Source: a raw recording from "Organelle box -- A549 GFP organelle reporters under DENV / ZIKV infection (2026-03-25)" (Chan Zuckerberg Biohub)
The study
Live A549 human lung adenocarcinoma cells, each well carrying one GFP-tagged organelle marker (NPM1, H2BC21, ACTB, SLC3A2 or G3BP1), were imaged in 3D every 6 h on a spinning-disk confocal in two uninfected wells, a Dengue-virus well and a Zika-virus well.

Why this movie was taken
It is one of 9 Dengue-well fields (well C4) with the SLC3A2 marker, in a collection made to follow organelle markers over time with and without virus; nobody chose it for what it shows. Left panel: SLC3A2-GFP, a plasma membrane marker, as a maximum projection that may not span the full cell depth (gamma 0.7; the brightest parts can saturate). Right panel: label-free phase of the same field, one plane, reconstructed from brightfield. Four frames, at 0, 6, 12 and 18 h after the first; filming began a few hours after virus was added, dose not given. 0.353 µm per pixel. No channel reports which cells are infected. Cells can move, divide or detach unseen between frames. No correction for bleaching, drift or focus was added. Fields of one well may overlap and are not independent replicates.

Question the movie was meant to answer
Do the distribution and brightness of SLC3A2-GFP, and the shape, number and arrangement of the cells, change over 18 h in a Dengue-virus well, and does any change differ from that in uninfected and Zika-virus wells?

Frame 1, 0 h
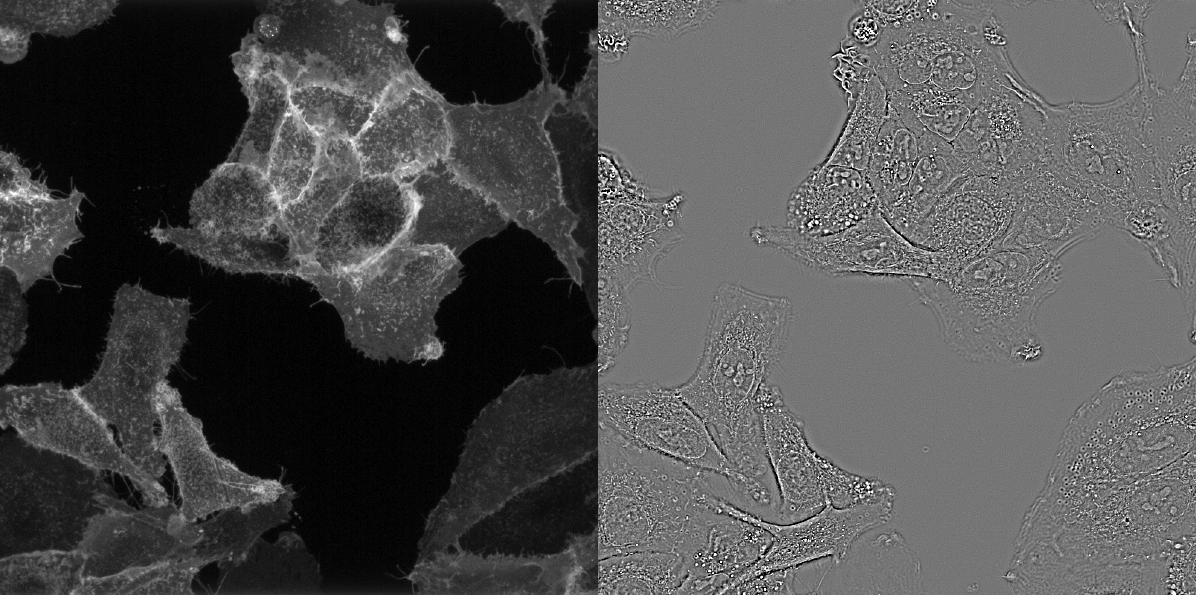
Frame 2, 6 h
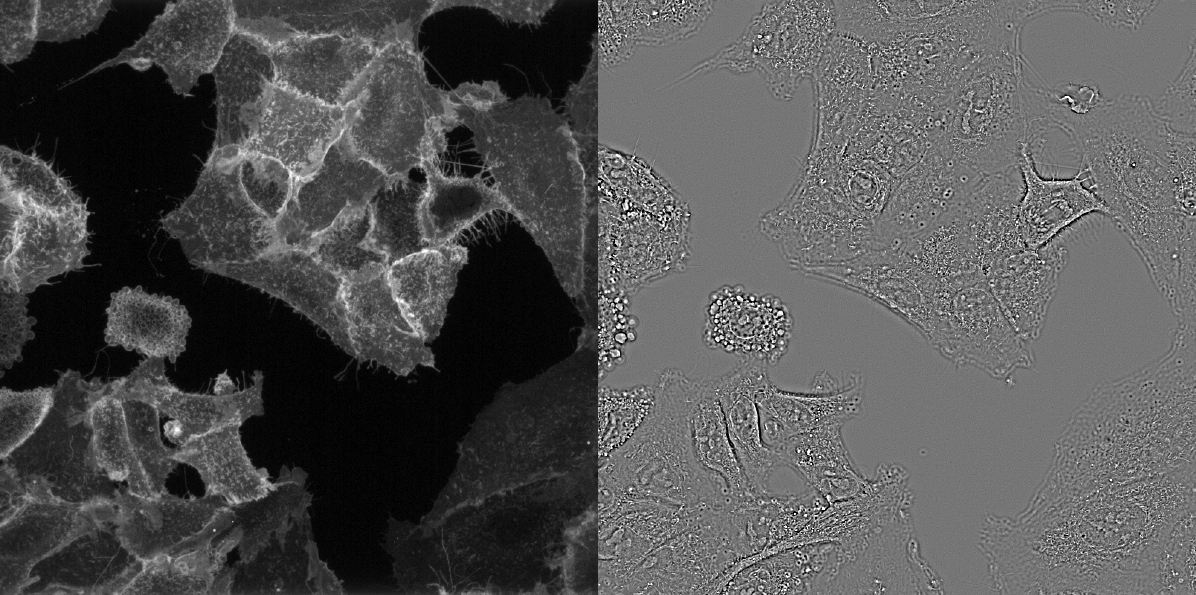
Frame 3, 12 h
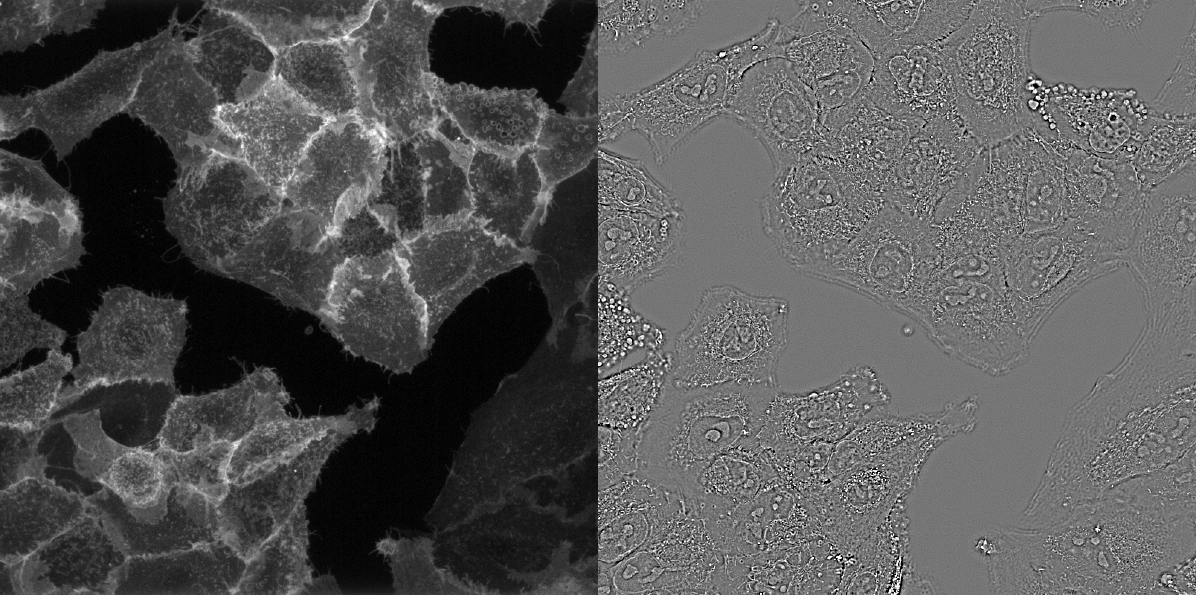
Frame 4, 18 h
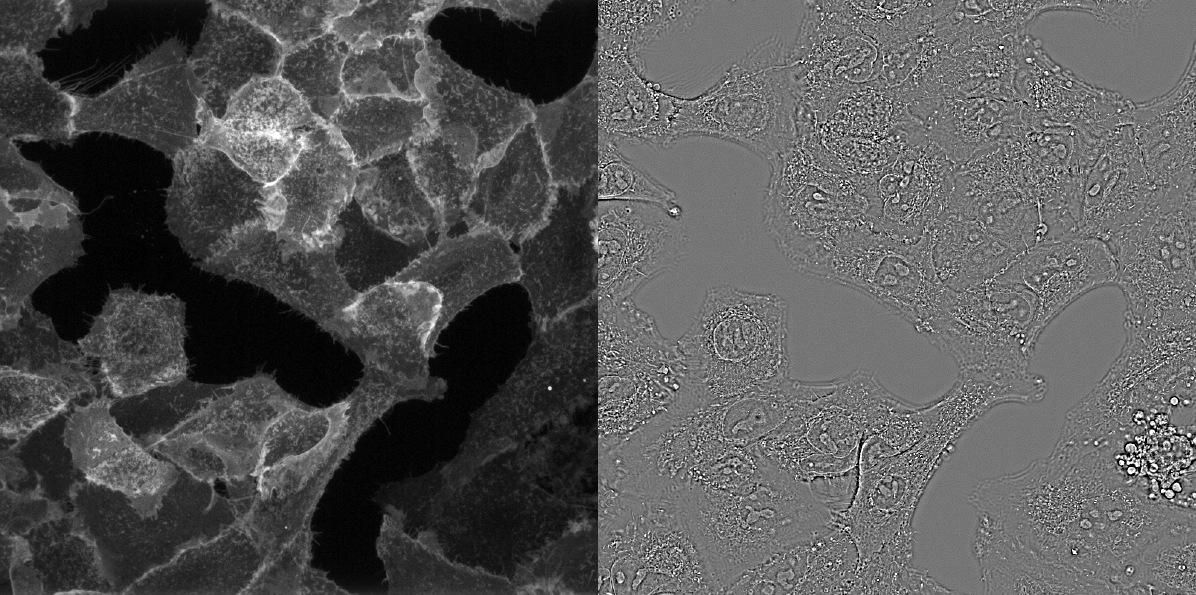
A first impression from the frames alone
One site passes from spread to blebbed to spread again, and the blebbed cell keeps a boxy footprint. Seen: a spread cell lies here at 0 h. At 6 h a compact cell fully covered in SLC3A2-lined blebs lies at nearly the same place, and at 12 and 18 h a flat, nucleated, four-sided cell lies there. The blebbed cell is roughly rectangular, like the flat cell that follows, and the site barely shifts while both islands rearrange. Inference: this is one anchored cell that bleb-coated its surface without letting go of its adhesion corners and then recovered. That differs from a mitotic ball or a detaching apoptotic cell. Replacement by a neighbour is not excluded by 6 h sampling.

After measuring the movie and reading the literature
A bubbling cell keeps part of its edge
At one site a flattened lung cancer cell gave way to a bubble-covered one and then to a flat one again while a 25-µm stretch of its edge stayed within about 1-2 µm for 18 hours, but two other bubbling sites did not keep their edges, and six-hour gaps cannot show whether one undivided cell or a daughter was there.

The tests that would settle this, frames between the 6 h samples, a nuclear label and an adhesion marker, are not in the data. What follows concerns one site.

Between two islands of A549 cells, a patch of substrate passes from a spread cell (0 h) to a compact, four-sided, wholly bleb-coated cell (6 h) and then to a flat cell (12 and 18 h). Projected fluorescence and single-plane phase agree, so the projection did not create it. The blebbed cell has a clear nucleus with nucleoli; it is neither a metaphase ball nor an evident apoptotic body.

The first reader said that the site barely shifts. That is true of part of the outline. A 25-µm upper edge stays within a median of 0.8 µm (90th percentile 1.4 µm, maximum 2.0 µm) over 18 h, at three mask thresholds. No other window in this field (0 of 550) and 12 of 582 in DENV_5 match it at the standard threshold; other thresholds give a few more, and the stretch was picked after the fact. The right side is partly kept. The left side moves by about 6 µm and the lower half was vacated, leaving 47% of the area. The two other sites that blebbed and respread did not keep their edges, so retention is 1 of 3. Adhesion was not imaged.

I infer that the same cell or its descendant held the site (about 80%). Whether it divided is open. Summed GFP (1346 at 0 h, 1335 at 12 h) and area are not halved, which favours no division, but a maximum projection is a weak measure. Against that, the blebbed cell's nucleus (141 µm²) and that of the narrow cell beneath it (107 µm²) add up to the original 238 µm² and lie on either side of its old position; that neighbour also matches the original cell's GFP. The nuclear shift of 19 µm and the brighter later cells leave room for a newcomer.

The sequence also occurs at one site in uninfected well A4, where one cell is followed by two blebbed cells, which looks like division. Dengue is therefore not required; rates were not compared. Two DENV_5 cells blebbed at most or all time points suggest that long-lived blebbing need not follow mitosis.

Nearest in print, daughters re-occupy the mother's footprint along retraction fibres (PMC7614879). Interphase cells rounded with Accutase also respread, with slipping adhesion tips, and a few percent of untreated tumour cells bleb spontaneously. The record is silent. What is left as new is one cell's edge kept through a blebbed state, and only if that cell did not divide.

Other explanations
1. Post-mitotic daughter re-using its mother's footprint, about 42%. For: nuclei at 6 h (141 µm², and 107 µm² in the narrow cell below) total 248 against 238 µm²; they flank the old nucleus along the mother's long axis, midpoint about (147.5,368) against (138,374); that neighbour's GFP, 0.103, matches the 0 h cell, 0.115, better than the other island cells, 0.17-0.21; the nucleus grows to 18 h; more nuclei lie in the lower island at 6 h; in the control one cell is followed by two. Against: GFP total and area not halved at 12 h. Projected nuclear area is a poor proxy for volume. 
2. Replacement by an unrelated neighbour, about 17%. For: 6 h gaps, nucleus 19 µm away, GFP per area up 24-40% in the later cells, left side displaced by 6 µm. Against: it would have to stop on the same 25-µm edge. A fixed feature of the substrate that stops any cell there is not excluded; none is visible in phase. 
3. Dying or detaching cell at 6 h, about 3%. Against: intact nucleus and nucleoli, spread cell afterwards. 
4. Metaphase ball: excluded at 6 h by the interphase nucleus. 
5. Processing: the blebs and edge appear in single-plane phase too, so the maximum projection did not create them, and each frame is a single time point. The projection can distort GFP per area, and the whole-field drift test is weak.

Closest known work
PMC7614879 (nearest; opened by keyword passages): MCF10A daughters respread along retraction fibres into the mother's footprint; Ras-V12 severs the fibres and reduces this. Same: footprint re-use after rounding. Differs: minutes-scale mitotic exit, another cell type; no hours-long bleb-coated state in the passages read. 
PMC10165398 (opened by keyword passages): interphase HeLa cells round on partial loss of adhesion, leave retraction fibres and can respread; adhesion tips slip, unlike in mitosis. Differs: Accutase-induced, in conditions chosen to avoid blebbing. 
PMC10778383 (opened by keyword passages): 0-5% of untreated HT1080 cells bleb spontaneously; drug-induced blebbing is reversible. Differs: no edge retention in the passages read. 
PMC6414319 (abstract opening only): dynamic versus apoptotic blebbing in human embryonic stem cells. 
Left as new, if the cell did not divide: an edge kept through a spontaneous blebbed state, in one cell.

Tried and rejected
Edge retention as a general feature of blebbing cells: rejected, 1 of 3 sites. First bleb detector missed the visible case; the recalibrated one also flags granules, mitotic cells and debris, so no prevalence is claimed, and only the first 80 of 112 hits were drawn, leaving out the last uninfected2_6 hits and all Zika hits. Local phase variance did not separate blebbed from normal cytoplasm. Summed GFP as a division test is inconclusive. Whole-field drift by correlation is unreliable: it failed in phase and gave one 11-px GFP value. Dengue as a requirement was rejected on one uninfected site. Searches for post-mitotic or prolonged interphase blebbing gave nothing closer.

